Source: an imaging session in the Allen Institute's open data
# A drowsy visual cortex bursts and rings while its cells keep reporting motion

For most of an hour this mouse sat still with a small pupil and a drooping eyelid. Every few seconds the mesh of axons and dendrites in one of its visual areas flashed, about nine times more strongly than moving dots could drive it on average. Some flashes took in all four areas under the microscope. In the forty-fourth minute the mouse roused, and for several minutes they all but stopped.

One would expect such a cortex to represent the world badly until it woke. Yet few cell bodies inside the flashing tissue fired strongly with it. Together the cells gave the direction of the dots correctly on 94% of drowsy trials and 92% of alert ones. In this animal, the loudest signal in the upper cortex and the message carried by its neurons were largely separate.

## The circuit and the experiment

Layer 2/3 excitatory neurons combine input from layer 4 with input from their neighbours and from distant cortex, and pass the result to other areas. Their cell bodies sit in neuropil, the packed axons and dendrites of cells near and far. Calcium in a cell body mainly reports that neuron's firing. Calcium in the neuropil reports the pooled traffic around it.

The mouse, a six-month-old male from the Allen Institute's OpenScope programme, made the calcium indicator GCaMP6f in its excitatory neurons (the Slc17a7-Cre;Camk2a-tTA;Ai93 line). Two depths, between 113 and 234 micrometres, were imaged in each of four areas, 9.5 times a second for 69 minutes. They held 512 cell bodies: 139 in primary visual cortex (V1), 201 in the lateromedial area (LM), 28 in the posteromedial area (PM) and 144 in the rostrolateral area (RL), which borders the cortex for touch.

There was no task. After gratings and two minutes each of grey and black screen came 2,024 one-second trials of moving dots. The dots filled the screen, or only a central patch roughly 25 degrees wide, or moved one way in the patch and another in the field around it. Usually all of them, or 60%, moved together; this share is called coherence. Judging by the pupil, the half-second gaps were dark, so each full field was also a step in brightness. V1 began to respond 40 to 60 milliseconds after the dots appeared.

The mouse ran for about 1% of the session. Here "drowsy" and "alert" mean the thirds of dot trials with the smallest and largest pupil, allowing for screen brightness. Four-fifths of alert trials came after the rousing. Whether the mouse ever slept is unknown.

## 1. Brief, large bursts are commonest in RL

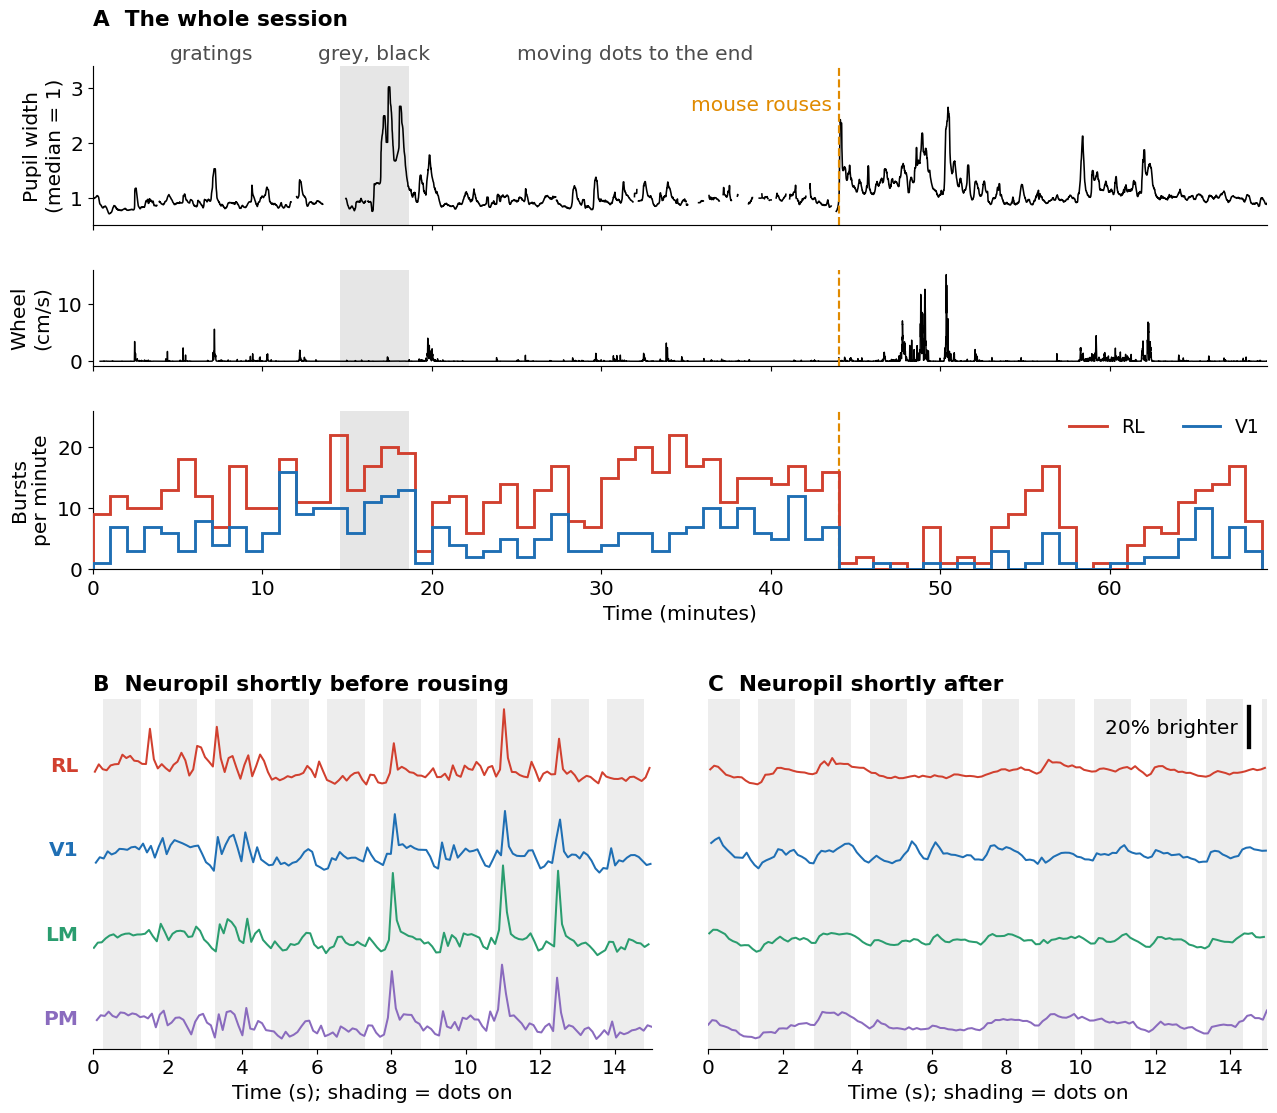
The neuropil of RL produced 750 bursts, counted as a brightening of more than 15% within a fifth of a second (panels A and B). That is 11 a minute, against 329 bursts in V1, 287 in LM and 245 in PM. The median RL burst was a 21% rise and the largest 62%, whereas the same tissue's average response to a full screen of dots peaked at about 2.3%. Bursts lasted about 0.14 seconds, near the microscope's limit. They were stronger in the upper plane of RL (26%) than in the lower (17%).

RL needed no stimulus to burst. It did so 16 times a minute on the grey screen and 22 on the black, and its rate was about the same while dots were showing as in the gaps. V1 differed: its bursts were four times likelier just after dot onset than later in the trial, so some were probably outsized visual responses.

Larger bursts reached further. V1 joined 13% of the smallest RL bursts and 72% of those above 30%. Overall, 59% of RL bursts crossed the threshold in RL alone and 13% did so in all four areas. The rare giants did not favour RL: bursts above 40% numbered 18 there and 22 in V1, where one reached 78%. Shared bursts peaked too close together to show which area led.

Brain movement and stray light are poor explanations. Bursts rose abruptly and decayed like calcium signals, were often far weaker in areas imaged in the same tenth of a second, and were all but absent from RL on the 143 trials with clear wheel movement.

Other work suggests what they are. Steinmetz and colleagues (2017, eNeuro) described brief, large events in Ai93 mice that resemble the spikes seen between seizures in epilepsy. These were strongest in somatosensory, motor and frontal cortex, only sometimes reached visual cortex, and appeared in one of five mice of this exact genotype. My guess is that RL lies at the edge of such a territory and receives its discharges. Without an electrical recording this remains a resemblance. Burst sizes also merge with ordinary fluctuations: with a 10% threshold, RL's lead over the other areas shrinks to about 1.5-fold. The smaller events may be normal drowsy waves.

## 2. Arousal shuts the bursts down

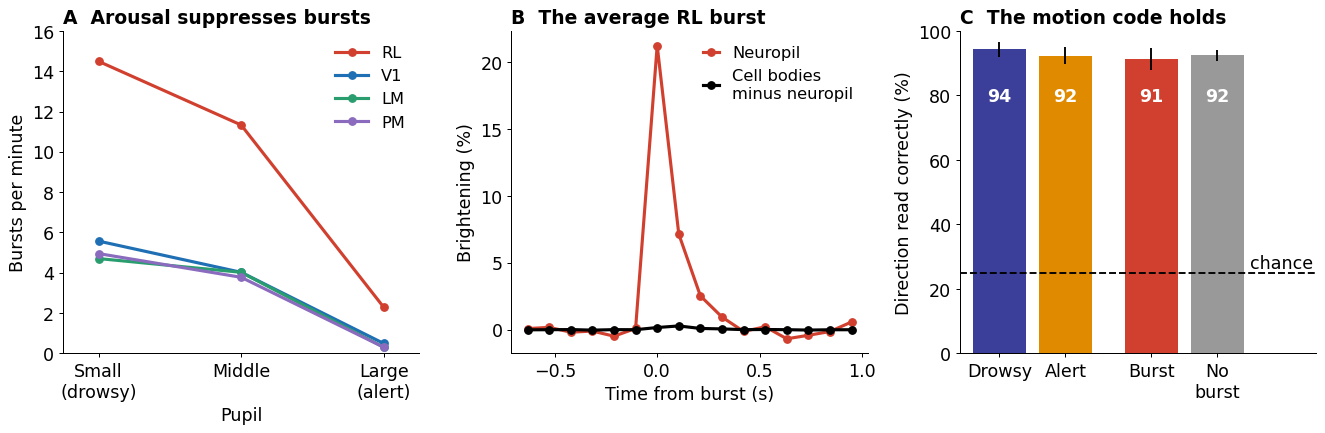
RL burst 75 times in the five minutes before the mouse roused and 4 times in the five minutes after. V1 went from 35 bursts to one. The pupil and the eyelid opening each widened by about a third. The wheel only twitched, and the first real run came almost four minutes later.

The relation held throughout the dot trials (panel A). RL burst 14.5 times a minute when the mouse was drowsy and 2.3 times when it was alert; V1 fell from 5.6 to 0.5. Even with the wheel still, RL's alert rate was only 4.0. The tissue was not simply running down, because RL returned to 12.5 a minute in drowsy spells late in the session. Nor did pupil size itself matter. Darkness doubled the pupil's width, and bursts continued at their highest rate.

Acetylcholine and noradrenaline, released during arousal, are known to break up synchronous activity in cortex and thalamus. In people with epilepsy, spikes between seizures become more frequent as non-REM sleep deepens (Whitmarsh and colleagues, 2026, Brain Communications). Probably the same principle applies here: drowsiness supplies the synchrony from which a burst can grow.

## 3. Few cell bodies fire strongly in a burst

During an average RL burst, cell bodies brightened by almost exactly as much as the tissue around them, as expected if its light were simply spilling into them. The neuropil rose 21%, and the cell bodies added at most 0.3% (panel B). That does not mean silence, since the dots themselves added only 0.3 to 0.4% in RL and V1.

Only 1.4% of RL cells showed a clear calcium rise of their own in a given burst, against 0.7% at comparable moments nearby. V1 was similar, at 1.5% against 0.8%. A field of dots recruited about as many, 1 to 2% at a time, with a far smaller neuropil signal. Seven of the 144 RL cells were recruited more often than chance, and none in more than a tenth of bursts. A single spike fired by every cell at once could hide within the neuropil signal, but strong firing by a sizeable subset could not.

My reading is that a burst is mostly input: a volley in axons and dendrites that seldom drives local neurons to fire hard. Its greater size near the surface, where long-range axons run, fits this. Fast inhibition recruited by the same volley could hold the cells back, although inhibitory neurons were invisible here. Steinmetz and colleagues likewise noted that such events may appear mainly in neuropil.

## 4. A minority of cells carries a strong direction signal

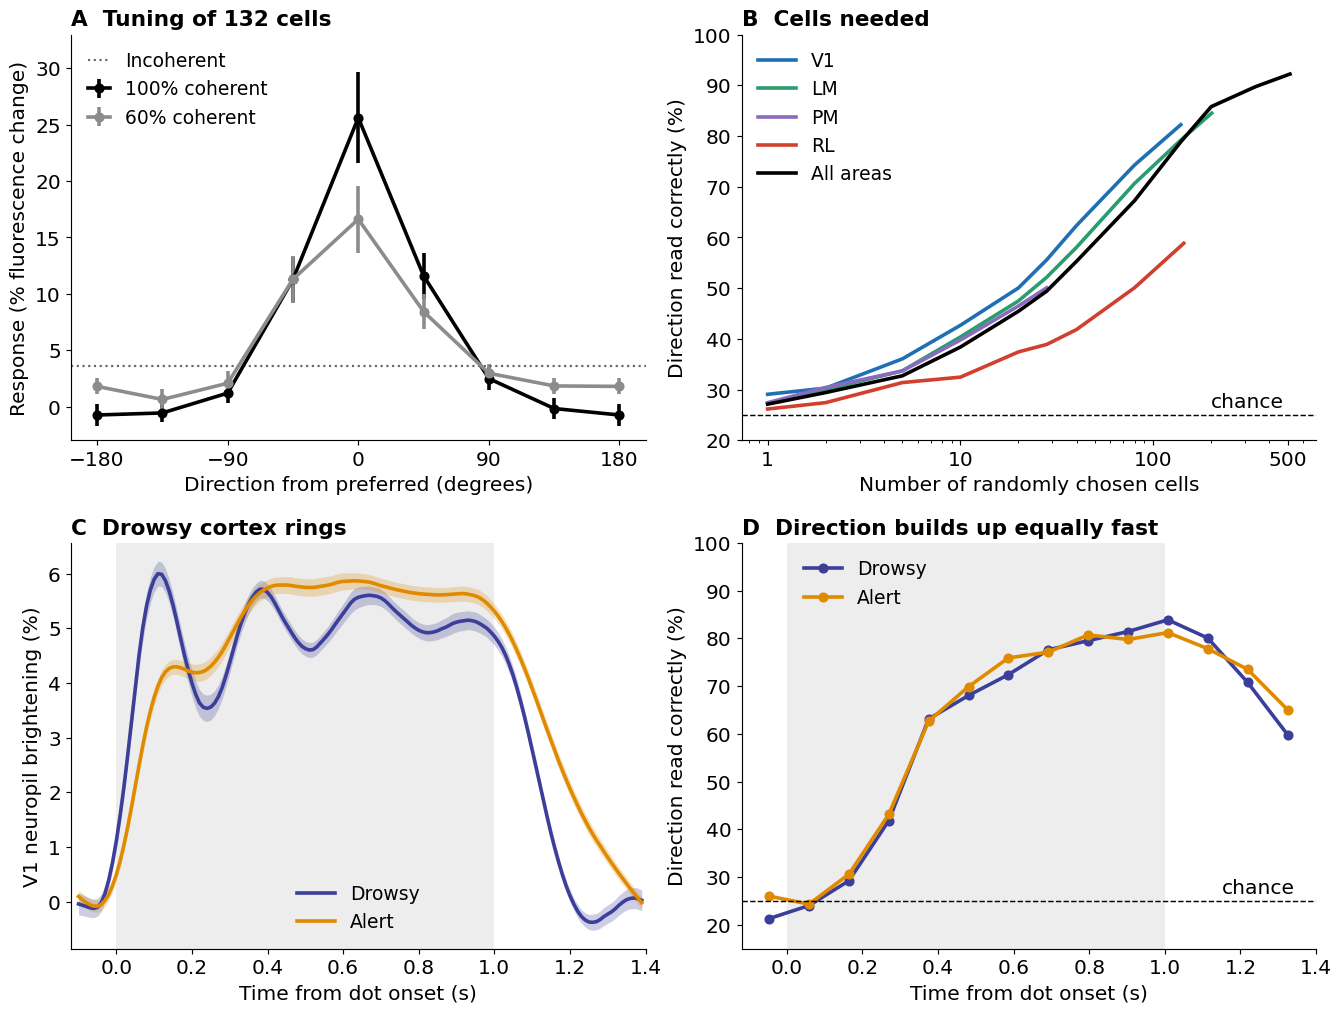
Uniform fields of dots revealed direction tuning in 132 cells: 40% of those in V1, 31% in LM, 5 of 28 in PM and 6% in RL, where 1% would pass by chance. These are the clearest cases; the more numerous patch-and-field trials exposed some preference in over half of all cells. Within V1, tuned cells were commoner in the deeper plane (50%) than the upper (27%).

On fresh trials, tuned cells brightened on average by 26% for their best direction (the median cell by 12%), by 11% for directions 45 degrees away, and not at all for the opposite one (panel A). At 60% coherence the best response fell to 17%, and incoherent dots gave 4%. The mean response across V1 and LM stayed between 3% and 4% at every coherence. Coherent motion therefore changed which cells fired much more than it changed the total. Shared inhibition could hold the total steady, but so could simple summation, since incoherent dots spread the same motion over all directions.

From all 512 cells, a simple linear readout identified which of four directions the field had moved on 92% of new trials, where chance is 25%. It scored 98% at full coherence and 87% at 60%. Ten random cells gave 38%, forty gave 55% and two hundred gave 86% (panel B). The five most informative cells alone gave 77%.

Removing the surrounding neuropil light from the cell bodies still left 90%. But the signal was not theirs alone. The small rings of neuropil around them, which probably hold branches of tuned cells, together gave 92%. Averaged over each area, the neuropil gave only 36%. Direction lay in the fine local pattern, whereas bursts lifted a whole area together.

RL was the weakest area. Eighty of its cells gave 50%, against 74% in V1 and 71% in LM. Blaming the bursts is tempting, but RL did no better in the alert mouse, when they were rare. Its receptive fields lay far into the lower corner of the mapped region, and an earlier survey found RL only moderately responsive to coherent dots (Sit and Goard, 2020, Nature Communications).

## 5. Drowsy cortex rings, but the direction signal is unchanged

In the drowsy mouse, the arrival of the dots set V1's neuropil oscillating, with fading peaks at 0.11, 0.38, 0.67 and 0.93 seconds, about 3.7 cycles a second (panel C). LM and PM rang in step with it. In the alert mouse the response climbed in two steps to a plateau. The first peak was larger in drowsiness (5.9% against 3.9%), while the sustained level was similar (5.2% against 5.7%). The drowsy peak and dip remained on trials without any burst.

Visually evoked rhythms of 3 to 5 cycles a second are known in mouse V1 (Einstein and colleagues, 2017, Journal of Neuroscience) and have been tied to the loop between thalamus and cortex (Nestvogel and McCormick, 2022, Neuron). A drowsy thalamus that answers a sudden stimulus with a volley, a pause and a rebound would produce this shape.

That first volley showed that something had appeared, but no direction could be read from it. About 0.1 seconds after onset, V1 and LM cells distinguished a bright full field from a lone patch on 93% of trials, yet were at chance (49%) on the two opposite horizontal directions. Direction is the subtler signal, and the slow build-up of calcium probably adds to its lag. The four-way readout from these cells rose to 63% by 0.4 seconds and 83% by one second, along the same curve in both states (panel D).

Over whole trials, alertness changed accuracy by −2 percentage points, with a plausible range of −6 to +2. Trials after the rousing likewise showed no benefit. No ceiling hid one, since sets of forty cells gave 56% when drowsy and 54% when alert. Nor did movement, as alert trials with a still wheel gave 95%. Trials with a burst in any area, often only RL, gave 91%, against 92% without (panel C of the previous figure). Even the 55 trials in which a burst struck V1 or LM in mid-stimulus gave about 90%, although so few could hide a small cost.

The cells did register arousal. About one in six followed pupil size, some rising and some falling. The population distinguished drowsy from alert trials 66% to 82% of the time. But a direction readout learned in either state still scored 88% in the other. Arousal probably acts on the shared timing of input and on individual excitability, while direction preference rests on wiring that does not change with state.

## 6. A moving field silences most cells that detect a lone patch

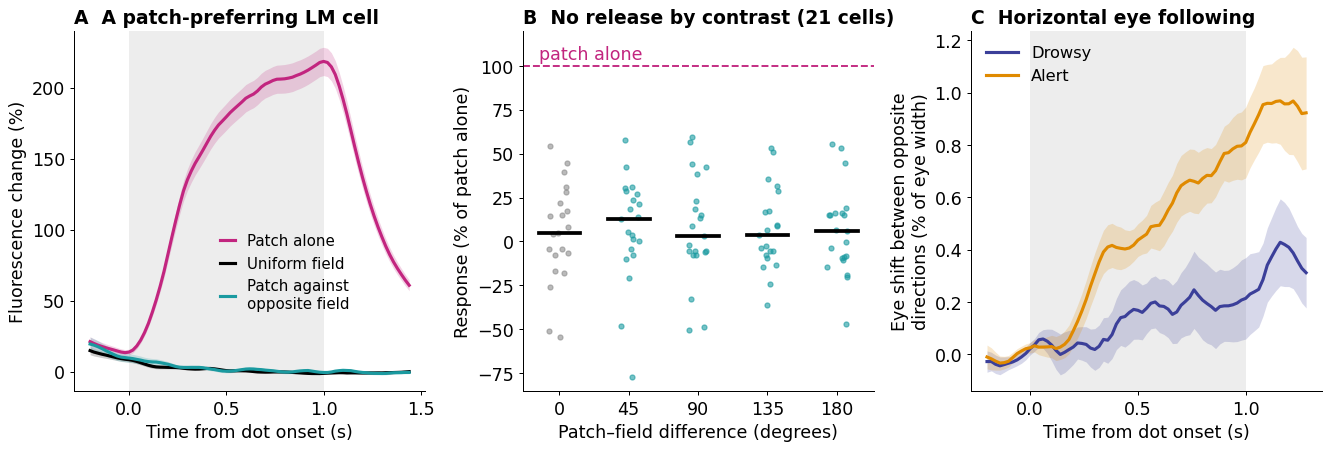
Twenty-one cells in V1 and LM, 6% of the total there, clearly preferred the patch alone to a full field. One LM cell responded on 82% of patch-only trials and on fewer than 1% of trials with a field (panel A). Most were not merely cells that liked a dark screen: steady blackness raised their activity about a fifth as much as the patch did, although a few also fired when a field switched off. Only two were tuned to the patch's direction.

A circuit built to pick out objects by relative motion should release these cells when the patch moves against its background. No release occurred (panel B). The median cell kept 5% of its response in a uniform field and 6% when patch and field moved in opposite directions. Suppression was about as deep on trials not used to select the cells, and it held in both arousal states.

The wider population also favoured the field. When the two motions differed, 283 cells distinguished the field's directions, and only about 30, all in V1 and LM, distinguished the patch's. Almost none of those belonged to the suppressed group. On the same trials, four-way readout reached 91% for the field and 42% for the patch. Knowing the field alone would give about 33%, because the patch never shared its direction.

Much of this imbalance is probably geometry, since even a lone patch's direction was read on only about 35% of trials. Mapped receptive fields in V1 and LM lay a median of about 21 degrees from the patch's centre, so most cells were looking at the field. The suppression is harder to explain that way, since a full field still puts dots where the patch was. Somatostatin interneurons are known to suppress layer 2/3 cells when stimuli grow large (Adesnik and colleagues, 2012, Nature). If they pooled over all directions, they would give this result. The full field also brightens the screen, however, which may contribute.

## 7. Drowsiness weakens the eye's horizontal following

The eye drifted slightly with the field, as in the reflex that steadies images on the retina. By the end of a typical trial, opposite horizontal motions had shifted the alert eye to positions 0.8% of its width apart (panel C). The drowsy eye still followed, but by 0.2 to 0.4%, depending on how poor tracking was handled. The difference survived matching for eyelid opening. Vertical following, though small, did not weaken, which argues against a simple failure to track the drowsy eye.

The pupil also became less responsive. After a dim patch-only trial it had widened by 40% in the alert mouse and by 11% in the drowsy one.

Eye movements cannot account for the cortical direction signal, since eye, pupil and wheel together predicted direction on only 36% of trials. Instead, the two came apart: horizontal following weakened while the cortex reported motion as well as ever. The reflex is known to run mainly through the brainstem, and my guess is that drowsiness lowers its gain there.

## 8. Activity on a blank screen holds a faint trace of the motion code

Without a stimulus, the 118 direction-tuned cells of V1 and LM spent about 0.6% of their time in large calcium transients, half as much as during the dot trials. Once shared neuropil light was removed, they were nearly independent. Pairs preferring similar directions had a mean correlation of 0.008, against 0.002 for pairs preferring opposite ones. Shuffled preferences produced so large a gap only 4 times in 1,000.

The gap also appeared between V1 and LM (0.007 against 0.002), where light cannot leak from one cell to the other. It came before any dots had been shown that day. Similarly tuned cortical cells are known to connect preferentially, and such wiring, or shared input, is the probable source. The effect is tiny and rests on four minutes of data.

## What this one mouse shows

The pooled neuropil of each area followed the animal's state, bursting and ringing in drowsiness and settling on arousal. The direction-tuned cells, and the fine pattern of neuropil around them, followed the stimulus throughout. The bursts may be an abnormality of this transgenic line, and the alert state here was mostly quiet sitting, so neither result need hold for a normal mouse that is running. The session does show that a striking disturbance in an area's pooled signal can leave its neurons' report of coarse motion direction almost intact.

